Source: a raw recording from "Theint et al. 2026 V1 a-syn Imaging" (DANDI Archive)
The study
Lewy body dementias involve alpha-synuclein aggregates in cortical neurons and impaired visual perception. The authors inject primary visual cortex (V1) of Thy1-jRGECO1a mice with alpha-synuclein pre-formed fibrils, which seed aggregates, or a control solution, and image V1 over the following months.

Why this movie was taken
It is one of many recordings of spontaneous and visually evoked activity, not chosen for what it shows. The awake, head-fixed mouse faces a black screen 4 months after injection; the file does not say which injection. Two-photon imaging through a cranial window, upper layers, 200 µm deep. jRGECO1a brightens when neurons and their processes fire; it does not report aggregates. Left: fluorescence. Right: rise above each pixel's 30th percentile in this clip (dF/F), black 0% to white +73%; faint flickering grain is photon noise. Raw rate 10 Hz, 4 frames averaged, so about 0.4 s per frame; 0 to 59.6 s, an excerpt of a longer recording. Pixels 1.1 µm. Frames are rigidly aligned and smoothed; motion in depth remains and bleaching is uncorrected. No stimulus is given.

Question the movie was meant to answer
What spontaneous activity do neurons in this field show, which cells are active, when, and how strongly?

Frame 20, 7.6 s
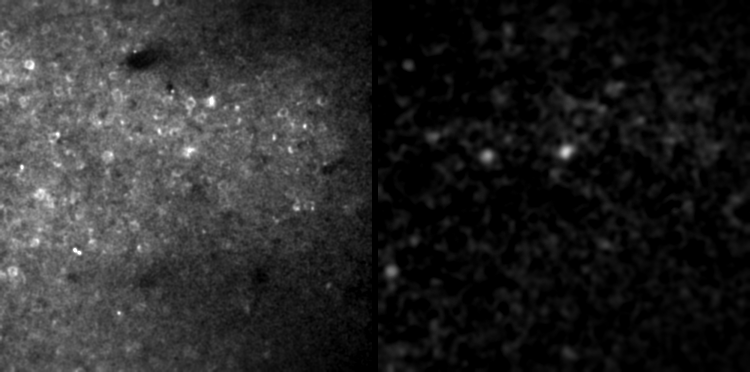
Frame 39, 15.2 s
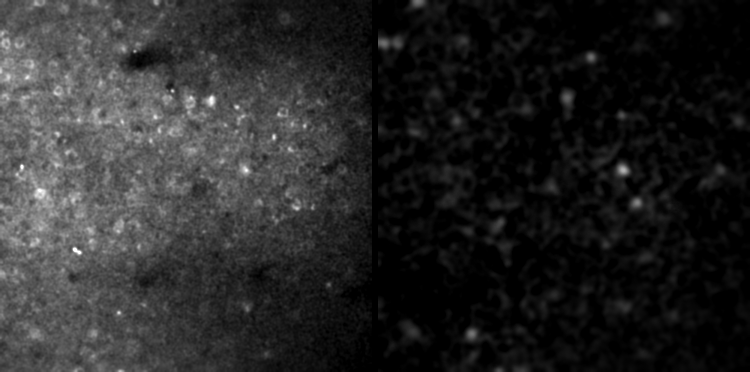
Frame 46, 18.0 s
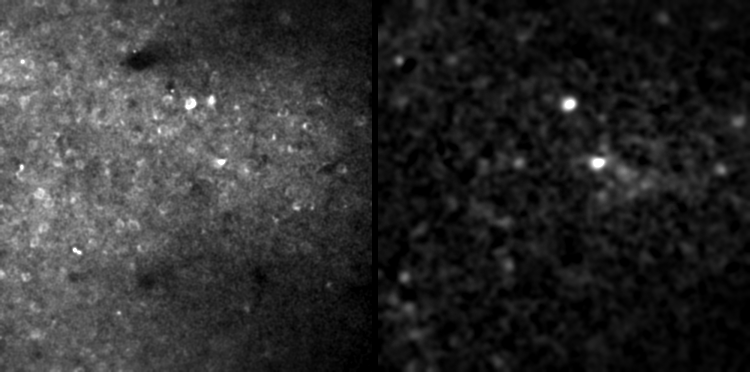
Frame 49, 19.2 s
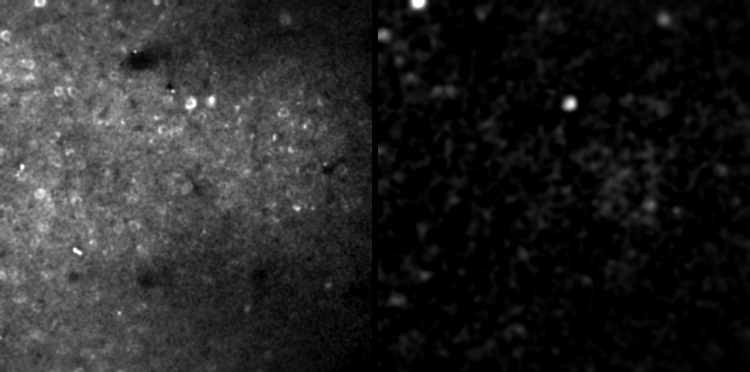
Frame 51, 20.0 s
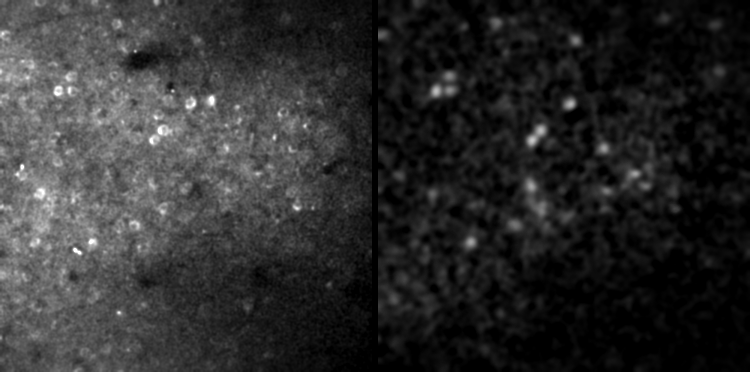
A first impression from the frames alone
The same subset of neurons seems to reassemble in several separate events. Seen: the 21.2 s group, earlier described as newly recruited, is largely present more weakly at 20.0 s: both touching cells, a soma below them, a lower-central soma and a lower-left soma. Most weaken or drop out at 20.4-20.8 s, then several return more strongly at 21.2 s. The upper touching cell and two lower-left somata are also raised together at 6.8 s. The lower-central and lower-left somata are raised together again at 28.8 s and, less certainly, at 59.6 s. Established: spontaneous V1 activity in other mice contains recurring ensembles. Inference: the apparently rotating cast may hide a recurring core, with 20.0 s as a weak rehearsal of 21.2 s. Frequently active cells can coincide by chance, and the same depth excursion could reveal the same cells repeatedly.

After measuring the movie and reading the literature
Some cells re-fire; a fixed group is unproven
In one minute of resting activity in a mouse's visual cortex, four of five picked-out nerve cells lit up in both of two flashes about a second apart, but the five did not gather again more often than chance at other times, and the mild repetition seen across the whole movie could partly come from shared background or focus changes.

The claim is that a changing cast of V1 neurons hides a recurring core, with 20.0 s a weak rehearsal of 21.2 s. The tests this needs are a core test outside the defining event, event overlap against a rate- and population-matched shuffle, and control for depth. The first came out not significant, the second mixed, and the third can only be approximated.

What is seen: of five named somata, five are above noise at 20.0 s and four at 21.2 s. Three of them fall to 14% or less in between and rise again; the lower-left cell stays raised. The lower touching cell is not part of the 21.2 s group, and the touching pair is bright, not fading, at 20.4 s. At 59.6 s only one of the five is above noise.

Core test: outside 18.4-22.4 s at least three of the five coincide in 3 frames, against 1.3 expected (p 0.147). With 19-22.8 s removed, 3 of 10 pairs remain positively correlated. Overlap test: the rehearsal pair shares four cells against 1.8 (p 0.074); 6.8/21.2 and 21.2/28.8 s share six each against about two (p 0.004, 0.006), 2 of 6 event pairs, weaker at other thresholds. 6.8 and 28.8 s do not match each other, and shared cells include one across the field.

Whole movie: pairing of onsets is more uneven than the shuffle, also after spacing ROIs and regressing background (p 0.004, 0.016). The measure finds an implanted five-cell, five-event set in 12 of 12 trials. But the excess of frame pairs sharing at least three onsets (19 vs 8.7) disappears on regression (4 vs 1.9, p 0.104). In the other movies pairing exceeds the shuffle in 4 of 5 before regression and 1 of 5 after it. Regression also removes real shared activity and power, so this neither proves nor excludes depth or neuropil effects. Unlike backgrounds at 20.0/21.2 and 21.2/28.8 s argue against a simple depth repeat for those events.

I therefore favour loose, changing co-modulation (about 55%), with shared background or depth (20%), chance (13%) and a discrete ensemble (12%) still open. The cause is untested. Four-frame averaging could blur order within 0.4 s, and the one-minute excerpt limits power.

Recurring spontaneous ensembles in awake mouse visual cortex are published (PMC8376248); nothing new is established beyond it. The source paper could not be opened. The injection is unknown, so nothing here bears on alpha-synuclein.

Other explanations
1) Shared background, depth motion or residual neuropil produces much of the recurrence: about 20%. For: background similarity correlates with activity overlap (r 0.20-0.25); 6.8/21.2 s backgrounds are alike (92nd percentile), 21.2/59.6 at the 97th; regressing five background components removes the frame-pair excess in 6 of 6 movies and the pairing excess in 4 of 6 (one of these four, rec_16236018, had none after thinning). Against: 20.0/21.2 and 21.2/28.8 s have unlike backgrounds (40th, 34th percentile); 6.8/21.2 (p 0.015) and 21.2/28.8 (p 0.002) overlaps persist after regression; the touching cells move oppositely; shifts at events <=0.4 px. The regression is ambiguous: the background contains neurites, and onsets fall from 550 to 393, costing power. No z-stack exists here, so depth cannot be settled.
2) Chance coincidence of busy cells picked by eye: about 13% as a full account; likely enough for 59.6 s. For: upper active in 23 of 150 frames, lower-left in 15; core p 0.147; 20.0/21.2 p 0.07-0.13. Against: whole-movie pairing excess.
3) A discrete recurring ensemble with 20.0 s as rehearsal: about 12%. For: 4 of 5 named cells at both 20.0 and 21.2 s; the 18-cell 21.2-21.6 s template reaches 8 hits elsewhere (null mean maximum 5.6, p 0.01, a check, though that frame shuffle does not keep transient duration). Against: frames with >=3 template hits at chance (28 vs 29.9); without 19-22.8 s only 3 of 10 named pairs correlate positively at p<0.05, and lower/lower-left is strongly negative (r -0.34); 6.8 and 28.8 s do not match each other; frame 51's best match is at the 33rd-77th percentile of frames, frame 54's at the 80th-96th; 19.6-21.6 s may be one event with staggered cells.

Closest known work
PMC8376248 (opened, passages read): layer 2/3 visual cortex of awake head-fixed mice, spontaneous activity before a static screen; recurring ensembles exceed circular-shift shuffles (2.8 stable ensembles vs 0.8). Same: re-use of co-active V1 cells beyond shuffle. Differs: GCaMP6, tracking for weeks. Left as new here: nothing established; only the unproven within-second re-firing of a few cells. PMC8643497 (opened, passages read): layer 2/3 of S1 after striatal alpha-synuclein fibrils; pairwise correlations raised during whisking, unchanged when stationary. Same: correlated activity in a fibril model. Differs: area, injection site. PMC11015011 and PMC9197391: search abstracts only, not opened.

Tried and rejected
Could not be run: full raw 10 Hz recording, z-stack depth estimate, behaviour regression, same cells in other sessions.
Processing: four-frame averaging can make cells firing up to 0.4 s apart look simultaneous and hides order; the 60 s excerpt limits power and event choice. Neither easily makes three cells fall and rise again. Measurements used the left fluorescence panel, not the dF/F panel, but it is 8-bit with clipped contrast, so peak sizes are approximate.
Rejected: spliced or duplicate neighbouring frames; lateral jitter at events. A check's core count (>=3 core cells in 4 frames vs 1.0, p 0.012) was circular, all 4 frames being at 20.0-21.6 s; replaced by a check. A check's onset tests were mixed: frame similarity p 0.56-0.61 and maximum overlap p 0.53 not significant; >=4 shared p 0.010 and pair variance p 0.002 significant; its ROIs could be close neighbours, hence the thinning in a check. In a check the main movie's maximum onset overlap was p 0.07; on all active frames, the frame-pair count was significant in only 1 of 5 other movies and below the shuffle in rec_16236098. ROI spacing in checks lost the lower touching cell; a check uses fixed discs.

